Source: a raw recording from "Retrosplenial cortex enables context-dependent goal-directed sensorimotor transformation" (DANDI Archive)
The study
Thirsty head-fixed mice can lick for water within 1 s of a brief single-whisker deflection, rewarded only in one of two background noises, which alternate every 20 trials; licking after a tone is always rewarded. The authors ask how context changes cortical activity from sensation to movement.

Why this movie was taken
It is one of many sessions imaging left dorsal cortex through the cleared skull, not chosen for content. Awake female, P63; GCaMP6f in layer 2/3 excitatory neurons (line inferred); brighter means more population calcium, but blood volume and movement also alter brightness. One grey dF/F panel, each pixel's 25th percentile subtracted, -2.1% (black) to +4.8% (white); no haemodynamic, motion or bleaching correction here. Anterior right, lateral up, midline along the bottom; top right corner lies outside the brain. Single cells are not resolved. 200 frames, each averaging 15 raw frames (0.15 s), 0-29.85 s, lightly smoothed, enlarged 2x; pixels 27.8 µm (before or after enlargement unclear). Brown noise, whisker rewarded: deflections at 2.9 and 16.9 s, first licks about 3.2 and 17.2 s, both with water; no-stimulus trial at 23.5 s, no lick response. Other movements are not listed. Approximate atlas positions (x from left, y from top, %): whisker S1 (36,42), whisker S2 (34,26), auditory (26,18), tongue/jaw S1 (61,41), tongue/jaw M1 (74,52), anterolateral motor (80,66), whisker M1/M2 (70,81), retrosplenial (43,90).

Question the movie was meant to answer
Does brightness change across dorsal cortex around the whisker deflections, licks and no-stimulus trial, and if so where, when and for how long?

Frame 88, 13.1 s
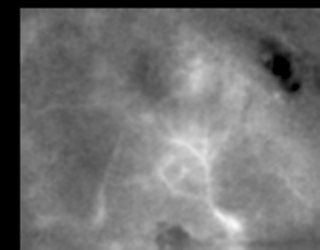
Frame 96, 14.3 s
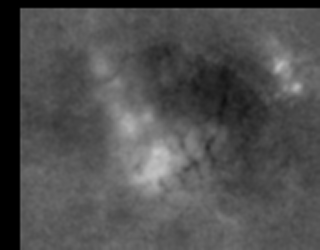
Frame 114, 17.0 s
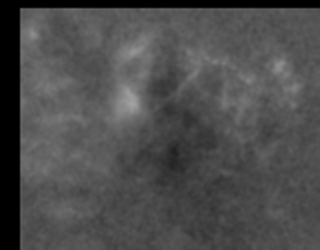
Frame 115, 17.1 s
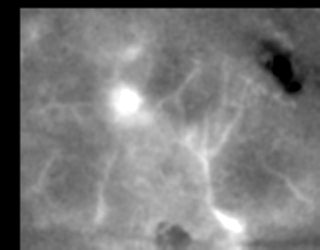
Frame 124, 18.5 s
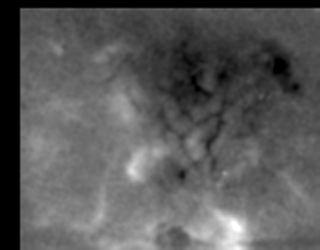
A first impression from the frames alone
Lateral/auditory cortex bursts seem to lead uncued sensorimotor or movement episodes. Frames and notes: auditory or just-lateral cortex brightens at 11.6 s (broad sensorimotor episode from 12.2 s), 15.3-15.5 s (S1-limb/trunk rise from 15.9 s), about 20.0 s (second limb/trunk burst follows), 22.4 s (broad rise follows), 26.3 s (movement signature one frame later) and 28.4-28.7 s (orofacial rise at 28.8 s). The notes treat the bursts as isolated, but the order repeats. Inference: a sound heard or made by the mouse could trigger movement, a pre-movement or arousal signal could reach auditory cortex first, or a facial twitch could start each bout. At 26.3 s the burst precedes the vein and margin change, so movement artefact does not easily explain that one. Both event types are frequent, so chance pairing is a serious alternative, and the site may vary between auditory cortex and its neighbour.

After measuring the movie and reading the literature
Auditory-edge bursts precede wider activity in one clip
In one 30-second recording of one mouse, five of five brief unprompted flashes at the sound-processing edge of the cortex were followed within 0.9 s by a rise in touch and movement areas, but other cortical sites did as well, other mice did not show such focal bursts leading reliably, and no video or sound was available to find the cause.

The lateral, auditory edge of this mouse's cortex flashes without any scheduled stimulus. Five clear bursts reach +2 to +3.5% dF/F at 11.7, 15.45, 19.8, 22.35 and 26.4 s; the sixth listed, at 28.5 s, is weak. They share one patch, x 27-34%, y 7-16%, and are focal: it jumps 1.9-4.0% while averaged sensorimotor cortex moves -0.76 to +0.52%. There is no vessel pattern, and the GFP animal has no such patch. Population calcium is the likely source, inferred; no tone occurs in this clip to confirm which auditory or temporal field it is.

Nothing here tests cause. Video and audio are absent, the mouse has one clip, and the specificity test went against a special auditory role: 12 of 60 cortical sites are followed by sensorimotor rises at least as often.

Within the clip the reported order holds. With a fixed rule, 5 of 5 bursts are followed by a rise within 0.15-0.9 s, against 0.44 at random times (p = 0.018) and 0.57 at times with the same preceding level (p = 0.049); other settings give p 0.003-0.048. These tests are exploratory and came after seeing the clip. The size of the rise does not pass the matched test (p = 0.11), A1-ROI detection gives 0.67 followed (p = 0.11), the cross-correlation of changes peaks at zero lag, and the best predictor pixel lies outside auditory cortex. Six of 11 rises have no burst. Four of five bursts also come 0.75-1.5 s after an earlier peak (p = 0.051), so "follows the last episode" is nearly as good.

Movement-like changes are indecisive. The vein jump follows 2 of 5 bursts and the margin change 4 of 5, neither beyond chance. At 26.3 s the patch does lead both by one frame, 0.15 s, so they do not cause it; but a movement can begin before its optical trace.

None of five other movies supports it convincingly. Of two other focal jumps, RD039a's was followed and RD039b's was not; RD055 and GFP events rise everywhere at once.

Averaging limits timing to 0.15 s, and a 30 s excerpt of a long session can give a lucky run. The source shows auditory-first order after tones only. The nearest work, PMC13326863, reports auditory neurons modulated by spontaneous twitches; PMC5883328 reports auditory depolarisation at running onset. What is new is only the order of five bursts in one clip. Shared arousal or a twitch is my best guess (40%), ahead of chance plus rebound (35%).

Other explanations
(1) Chance plus rebound from a preceding low: about 35%. For: matched rise size p = 0.098-0.33; matched null already 0.57 followed; 4 of 5 bursts come 0.75-1.5 s after an earlier SM peak (p = 0.051); few events, thresholds chosen after viewing. Against: 5/5 followed across eight settings, matched p 0.003-0.048.
(2) Incidental or self-made sound, then movement: about 18%. For: patch lies near tone-response sites of other mice, (27,19) RD055 and (23,26) RD039b; sound-evoked twitches are known (PMC13326863). Against: continuous background noise; no audio; no tone in this clip to map the site; vein jumps also occur with no burst.
(3) Preparatory auditory signal starting self-initiated movement: about 6%. Against: no site specificity, rises without bursts.
(4) Blood, motion or margin artefact as the source of the bursts: about 1%. Against: compact patch, no vessel pattern, at 26.25 s it rises before vein and margin; GFP patch jumps only 0.13-0.14 with SM larger.
PROCESSING. Averaging 15 raw frames sets 0.15 s resolution, so the one-frame leads at 22.35 and 26.3 s could be shorter, though averaging cannot invert order. A fixed 25th-percentile subtraction and 0.8 px smoothing cannot create bursts or lags. Choosing 30 s of a 283,625-frame session can produce a lucky run of five. Later blood-volume signals, uncorrected here, can shape the lows before bursts and thus the rebound.

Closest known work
Nearest: PMC13326863 (opened, passages): two-photon in mouse auditory cortex; 6.3% of neurons modulated by spontaneous whisking twitches; tones trigger near-identical twitches. Same: auditory cortex activity around uncued small movements. Differs: single neurons with video; no widefield burst-to-cortex order in the passages read. Left as new: only the order of 5 of 5 focal bursts before sensorimotor rises, in one clip.
PMC5883328 (opened, passages): widefield voltage imaging; auditory and V1 depolarise at locomotion onset, barrel cortex hyperpolarises. Differs: running, not isolated bursts.
PMC13313688 (source, opened, passages): A1-first order, after tones only.
PMC9671502 (opened, passages): widefield activity predicts self-initiated actions seconds ahead; my search for "auditory" returned no passage on that area.
PMC11136495 (opened, passages): pan-cortical imaging with whisk, walk and twitch; no auditory lead seen.
PMC9905016 (abstract only): sound-evoked V1 activity predicted by small body movements.

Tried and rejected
My first draft called the order mostly chance and the novelty not real; that rested on rise size, A1-ROI detection and a lateral test that dropped 26.3 s. The rerun gave 5 of 5, so I withdrew that. I also withdrew "no movement signature after 15.3 and 19.65 s": the vein shows none, but the margin changes at 15.9 and 19.95 s. A1-on-SM residual biases toward low SM; not used for lags. Circular shift (p = 0.00) does not control SM level or hand selection. RD045 p = 0.0 in a check is meaningless (no bursts). The 5/5 tests are exploratory, in one clip, uncorrected for the choices tried.

